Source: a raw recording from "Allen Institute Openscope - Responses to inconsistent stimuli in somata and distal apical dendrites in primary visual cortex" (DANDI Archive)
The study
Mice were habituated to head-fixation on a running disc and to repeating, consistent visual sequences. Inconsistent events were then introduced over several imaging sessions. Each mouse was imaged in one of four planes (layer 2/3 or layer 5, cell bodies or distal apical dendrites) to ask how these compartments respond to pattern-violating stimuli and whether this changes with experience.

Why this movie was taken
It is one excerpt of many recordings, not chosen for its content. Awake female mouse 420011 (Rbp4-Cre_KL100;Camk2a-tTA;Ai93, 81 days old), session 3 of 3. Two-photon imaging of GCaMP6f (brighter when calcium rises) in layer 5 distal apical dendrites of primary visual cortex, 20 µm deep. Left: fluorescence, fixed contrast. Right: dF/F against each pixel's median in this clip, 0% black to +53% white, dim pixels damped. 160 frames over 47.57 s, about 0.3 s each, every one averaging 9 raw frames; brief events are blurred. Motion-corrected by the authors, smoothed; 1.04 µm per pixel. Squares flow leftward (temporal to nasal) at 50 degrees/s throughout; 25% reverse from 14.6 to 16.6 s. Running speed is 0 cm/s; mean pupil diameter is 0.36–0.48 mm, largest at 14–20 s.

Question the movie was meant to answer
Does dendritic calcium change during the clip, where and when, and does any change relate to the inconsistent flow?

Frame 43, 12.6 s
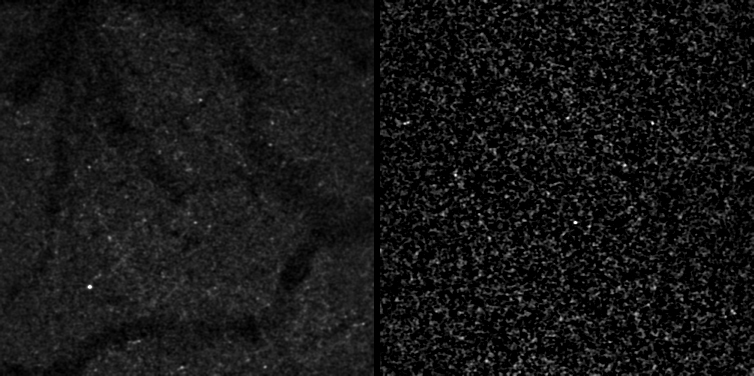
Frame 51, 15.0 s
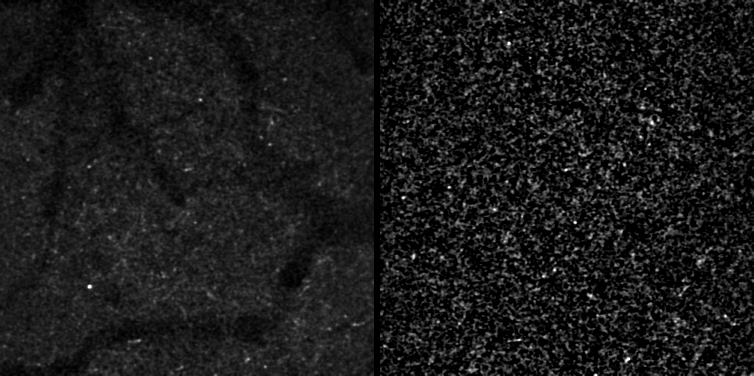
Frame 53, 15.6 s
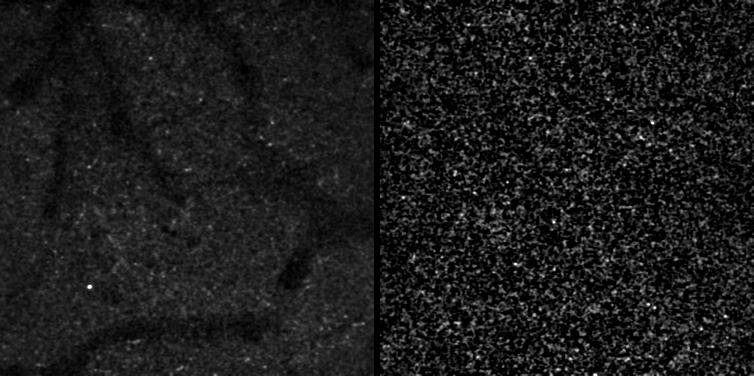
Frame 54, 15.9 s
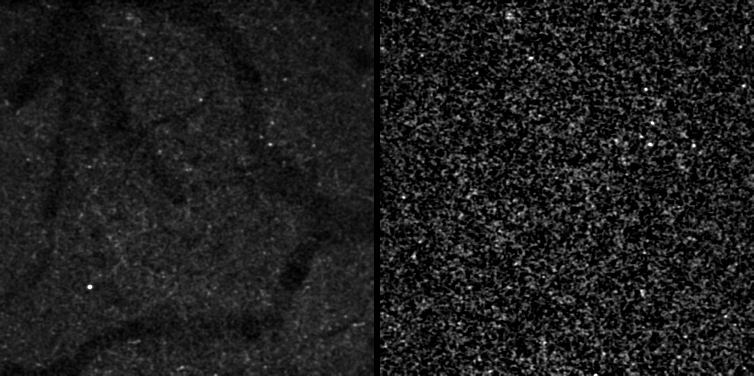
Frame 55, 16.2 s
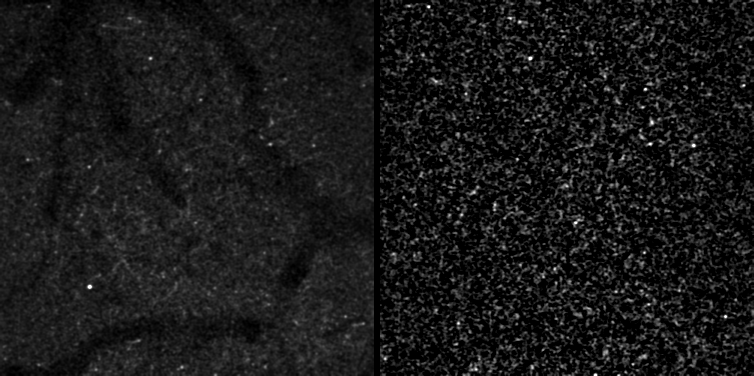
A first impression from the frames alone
The tufts step into a sustained brighter state 2 s before the reversal, then leave it gradually. By the notes' measurements, neuropil signal rises about 8% within one frame at 12.6 s, plateaus through the reversal (about 11% at most), then falls from 17.4 to 18.8 s. Puncta are recruited at the same onset. The abrupt onset and slower end look like a global state switch (inference: arousal or neuromodulation, possibly a small posture change in a mouse that is not running). Locked averages that lack a pre-event baseline would credit such an episode to the violation. A depth shift is not excluded: far more resting structures brightened than dimmed, but a tilt into denser neuropil could do that too.

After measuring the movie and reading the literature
Dendrites brighten before the visual surprise
In one episode in one mouse sitting still, the fine dendrite layer of visual cortex brightened by about 9% over roughly two seconds, starting before the surprising stimulus and roughly together with a widening of the pupil, which fits a brief change in alertness, although that cause was not tested directly.

The cause could not be tested: no face video, raw-rate pupil, z-stack or structural channel was available. And one result runs against the arousal reading: of five sustained rises in six movies, only two came with a clear pupil widening.

What is seen is one episode in one movie. The layer of fine L5 dendrites brightens before the reversal. Measured against vessels, the signal dips at 10.5-12.3 s, climbs from about 12 s, reaches +8.7% over the opening baseline, and fades by about 20 s. All nine tiles rise, and a vessel-free measure agrees, from 0.95 to 1.13.

The first reader's shape needs softening. Part of the step is recovery from the dip, a two-second ramp fits better than a one-frame step, and puncta multiply about a second after the rise begins. The strongest apparent brightening in the right panel, at 15-16 s, is mostly an additive background change shared by vessels.

The reversal did not start the rise. Nor is an added response shown: the earlier climb predicts 8.1%, and 9.0% was observed. In two of five other movies a rise does fall near the inconsistent stimulus.

Meanwhile the pupil widened from 0.40 to 0.48 mm in a still mouse. Neuropil and pupil correlate at 0.80 here, but only 0.23 outside the episode. The better evidence is pooled: without this movie, mean r is 0.58 in the other five, 0.49 detrended, p about 0.0001 or below. Three of those five are clear, two weak. Neuropil never peaks later than pupil (0 of 6), which argues against extra retinal light, though here the lag is zero, so a lead is not shown. I put a brief arousal episode at about 65%.

A depth shift is the main rival. The pattern changed more than in controls, but 129 of 387 resting puncta brightened and none dimmed. Mixing a displaced image into quiet frames did not reproduce this (my earlier simulation in a check was flawed). A tilt into denser tissue was not simulated. Averaging and smoothing cannot create a 5-s rise, but this single plane and short excerpt cannot settle depth or frequency.

The source papers' passages do not report it. Their traces are neuropil-subtracted and flow responses use the preceding 2 s, which largely guards against the feared confound. The nearest paper opened shows modulatory axons in V1 layer 1 active before dilation in still mice. Left as new is only a similar relation in L5-line layer 1 signal: a new case of a known kind.

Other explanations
1. Depth shift or tilt, about 15% as the main cause. For: the noise-corrected match to the resting picture falls to 0.95 (controls 0.985-0.994), so the pattern did change. Against: 129 of 387 resting puncta rose above z 3 and 0 fell below -3 (controls 3-24 up, 2-6 down); local contrast after gain normalisation, 77 up and 4 down (controls 2-28 up, 1-9 down). Simulated mixing of 5-20% of a displaced image into a quiet window gave at most 3 up after normalisation, with or without 12% gain. My earlier simulation (33 up, 55 down) used the plateau frames and so contained the real brightening; it is superseded. These mixtures mimic loss of plane only; a tilt into denser, brighter tissue was not simulated and is not excluded.
2. Response to the reversal: cannot start the rise. It may add to it: 5.8% in the 2 s before, 9.0% in the 2 s after; extrapolating the earlier climb predicts 8.1% against 9.0% observed, so no separate addition is shown. About 20% that it contributes. Elsewhere 2 of 5 (other3 -2.3 to 4.4, other6 -1.3 to 6.0) rise near inconsistent onset and 3 of 5 do not.
3. More retinal light through a wider pupil, about 5%: predicts neuropil after pupil; it peaks later in 0 of 6 movies.
4. Additive light or detector offset, under 3%: explains the common 14.7-16.2 s rise only.
5. Vessel dilation, under 3%: width 22.9 px before, 23.5 at plateau, 22.8 after, sd 2.0, one vessel; no change seen, though a small one would be missed.
6. Chance slow fluctuation coinciding with the pupil, about 10%: p for this clip alone is only 0.042.

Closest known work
Nearest: PMC5105162 (opened). Same: still mice, V1, layer 1, activity before or with dilation. Differs: modulatory axons, not L5 dendrites. Left as new: only that Rbp4-line GCaMP6f layer 1 signal in V1 shows a similar pupil relation, in a few short clips.
PMC5883328 (opened): arousal depolarises then hyperpolarises mouse V1; pupil predicts better than running. Wide-field voltage, mostly running-related.
PMC6974354 (opened): L5 tuft calcium in V1 is widespread and rises with locomotion; arousal is named as untracked.
PMC5519560 (opened): V1 neuropil is coherent to at least 200 um and depends on brain state; L2/3, no pupil.
PMC10860604 (opened) and PMC10192216 (opened): same data, no such analysis found.
Reimer et al. 2014 (Neuron): listed in a check's references, a lead only; not opened.

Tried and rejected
Light leak as the whole cause: rejected. Lateral motion: below 0.4 px. Pure gain without pattern change: rejected, match fell to 0.95. One-frame step: a ramp fits better. Neuropil lead in this movie: not shown, best lag zero. Separate reversal response: not shown. Missing baseline as a flaw in the published flow analysis: not supported, it uses the preceding 2 s. First depth simulation: flawed, replaced. First cross-movie script failed, rerun as a check. Vessel width: no change seen; my first draft wrongly said this had no output.

